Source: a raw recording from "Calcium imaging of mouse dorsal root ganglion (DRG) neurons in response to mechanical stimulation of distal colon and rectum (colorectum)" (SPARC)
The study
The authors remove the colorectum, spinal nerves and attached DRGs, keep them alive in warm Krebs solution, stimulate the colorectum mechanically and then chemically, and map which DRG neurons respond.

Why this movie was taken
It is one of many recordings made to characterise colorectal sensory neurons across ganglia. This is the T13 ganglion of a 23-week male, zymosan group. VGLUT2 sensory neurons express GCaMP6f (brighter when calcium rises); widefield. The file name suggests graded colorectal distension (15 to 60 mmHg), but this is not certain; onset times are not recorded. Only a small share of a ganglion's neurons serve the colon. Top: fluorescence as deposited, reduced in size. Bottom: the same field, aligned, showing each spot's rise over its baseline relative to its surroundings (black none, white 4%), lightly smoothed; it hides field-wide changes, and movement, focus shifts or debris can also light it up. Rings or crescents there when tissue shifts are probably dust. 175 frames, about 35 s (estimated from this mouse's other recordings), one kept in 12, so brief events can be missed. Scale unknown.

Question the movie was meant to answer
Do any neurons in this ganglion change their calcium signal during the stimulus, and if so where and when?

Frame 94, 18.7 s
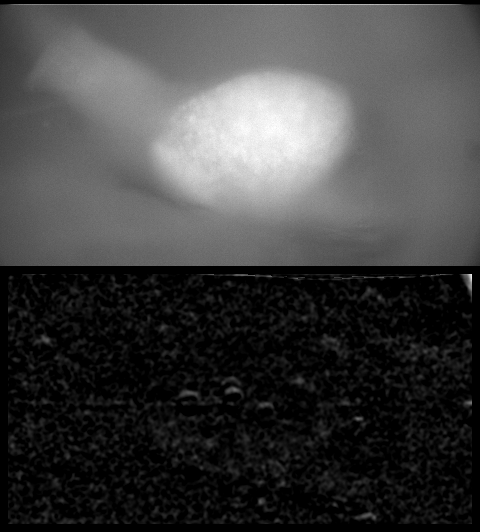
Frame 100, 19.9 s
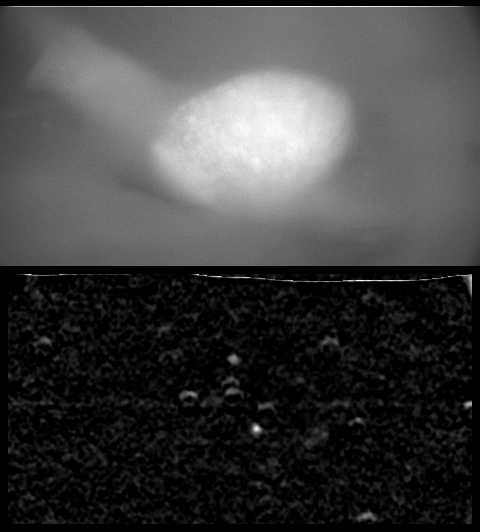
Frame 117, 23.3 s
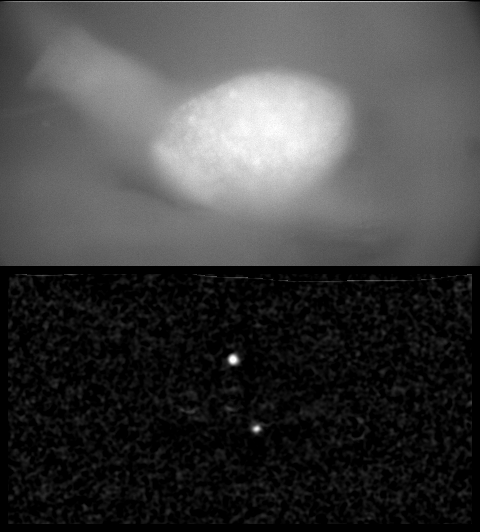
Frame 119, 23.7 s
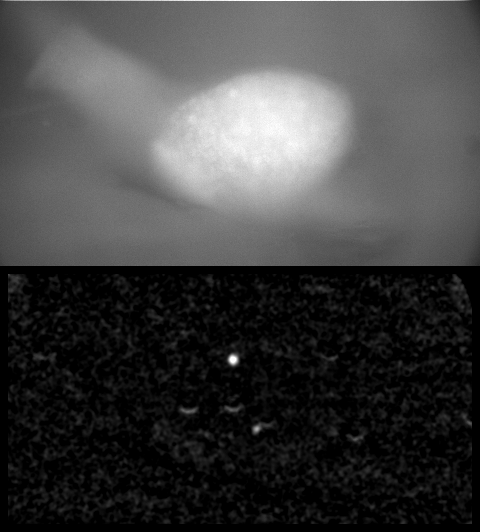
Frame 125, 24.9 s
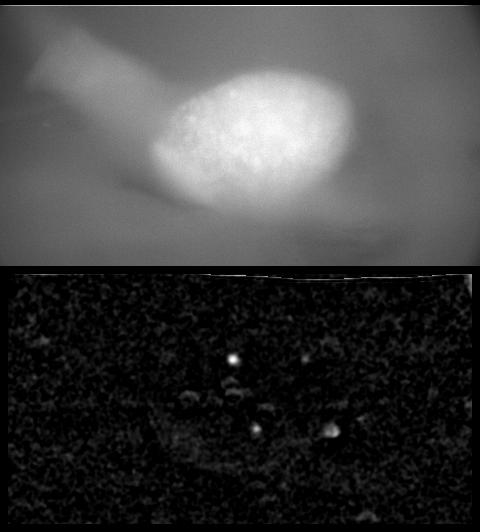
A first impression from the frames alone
Two separate neurons switch on about half a second after the third tissue excursion begins. Seen: the crescents have inverted by 18.7 s, and both somata emerge at about 19.1-19.3 s while the crescents then stay nearly constant. Neither cell is visible during the two smaller excursions. Inference: the shared onset just after a larger displacement fits higher-threshold stretch afferents recruited by a distension step, and is better evidence for a stimulus link than the near-simultaneity alone. The neurons or their axons could also be excited directly by a tug on the nerve, and one coincidence cannot exclude spontaneous firing.

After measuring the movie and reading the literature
Two neurons fire together during third distension step
Two of seven active sensory neurons in a mouse spinal ganglion lit up together about half a second after the third of four growing tissue shifts (probably 45 mmHg gut distension), but neither gave a new response to the larger fourth shift, so one trial cannot tell stretch sensing from chance firing.

The test that matters most could not be run, and the nearest substitutes do not support the claim. Repeating the steps in this plane, or moving the nerve without distending the gut, is not in the files; the one repeat distension run, at another depth, does not show the pair, and the larger fourth step evokes no new rise.

A distended gut pulls on its nerves, so a neuron that lights up as the ganglion shifts may be reporting stretch, or merely be firing then. The observation holds for 2 of 7 active neurons in one trial. The deposited stack was aligned before we saw it, and the black border left behind records four growing excursions starting at frames 30, 61, 93 and 125. The published protocol is 5-s steps of 15, 30, 45 and 60 mmHg, so the third is probably 45 mmHg (inference). On raw fluorescence both neurons leave baseline at frames 95.5 and 95.7, 0.5-0.7 s after the shift, and are flat in steps one and two. The rise is in raw grey values too, and none of 145 control spots does it, so alignment and the processed panel did not create it. Keeping one frame in 12 limits timing to 0.2 s.

The first reader left out the fourth, largest excursion. A response half the size of the third would have been detected in either cell; one of 30% would not. The source's high-threshold class should respond at 60 mmHg. One cell in a sacral movie does behave that way: silent at the first movement, rising at each of the next three.

Ongoing firing is an equal rival. Four of the seven cells are active before anything moves, another starts as step three ends, and two of six detected onsets follow a step against one expected. The chance of two cells locking to one step is 0.03 to 0.19 depending on the window, or 0.09 to 0.16 if all onsets are shifted together; the windows were chosen afterwards. The upper cell also rises again with no movement and outlasts the step.

I put recruitment by the 45 mmHg step with later adaptation at about 40%, coincident firing at about 40%, and the rest on nerve tug, gut contraction or artefact. Cause and mechanism are untested. The nearest paper, PMC7991386 (opened), already reports high-threshold distension afferents in these ganglia; all that would be new is the missing 60 mmHg response, which a single trial cannot carry.

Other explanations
1. Ongoing firing coinciding with the step, about 40%. For: 4 of 7 active cells are active before any displacement ((160,303), (136,292), (132,309), (100,334)); a fifth, (167,335), rises at 117-119 as step 3 ends; only 2 of 6 detected onsets follow a step against about 1 expected, P = 0.25; two of five cells starting within one frame happens by chance in 16% of shuffles. Against: the pair starts together and close after a step.
2. Direct tug on ganglion, root or nerve, about 10%. For: movement precedes firing. Against: the larger step 4 gave no new rise. No gut-disconnected control.
3. Distension-evoked gut contraction or local deformation of serosal/mesenteric endings, about 7%; could give one-off firing; untested.
4. Movement, focus, dust or processing artefact, under 3%. The signal is in raw grey values and in ratio; 0 of 145 control spots do it; U stays bright after the tissue returns; dust rings follow displacement, the cells do not.
5. One cell seen twice by scattered light: excluded by different time courses.

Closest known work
Nearest, PMC7991386 (opened): same preparation, stepped distension, HT-muscular class in thoracolumbar DRGs. Differs: that class responds at 60 mmHg too. Left as new: only the unreplicated absence of a new response at the largest step.
PMC6513768 (opened): same method, L5-S1; HT threshold above 20 mmHg; GCaMP6f usually back in 1-2 s. No 45-only responders in the passages read.
PMC6288476 (passages read): serosal and mesenteric splanchnic afferents respond to high-threshold stretch; a review of nerve recordings and anatomy.
PMC11017743 (abstract passages read): spontaneous calcium activity in L4 DRG of inflamed mice; supports the rival; somatic, in vivo.
PMC12140901 (passages read): clustered firing of adjacent neurons triggered by vessel movement after nerve injury; poking evoked none in 8 normal isolated DRGs. Our two cells are not adjacent.

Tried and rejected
Registration residual as a movement measure: useless because the deposited stack is already aligned; border width used instead.
Lyr1_2 as a simultaneous second focal plane: judged unlikely. Dust rings sit within about 2 px of the same places, suggesting one camera, and the cell at (136,292) has a different trace (r = 0.60 at the 2-frame step offset). Not proven, since dust on shared optics could show in both cameras. If it were simultaneous it would not be a repeat at all. 3 of its 4 active cells stay under 1% in Lyr2_2, so absence of U and L is weak evidence.
Shear runs: largest 4-frame rise at U and L 0.41-0.77%, SD 0.29-0.35%; Lyr1_3_S carries the other layer name.
T12 movie: first script used the wrong layout, redone; movement too irregular to time steps.
Permutation: few events, and the detector missed cells already active at frame 1; significance depends on the window.
U decay fit with free offset hit its bound.
Correction: 3 SD crossing is frame 97, not 96 as zero-based a check printed.
A check failed on an import.

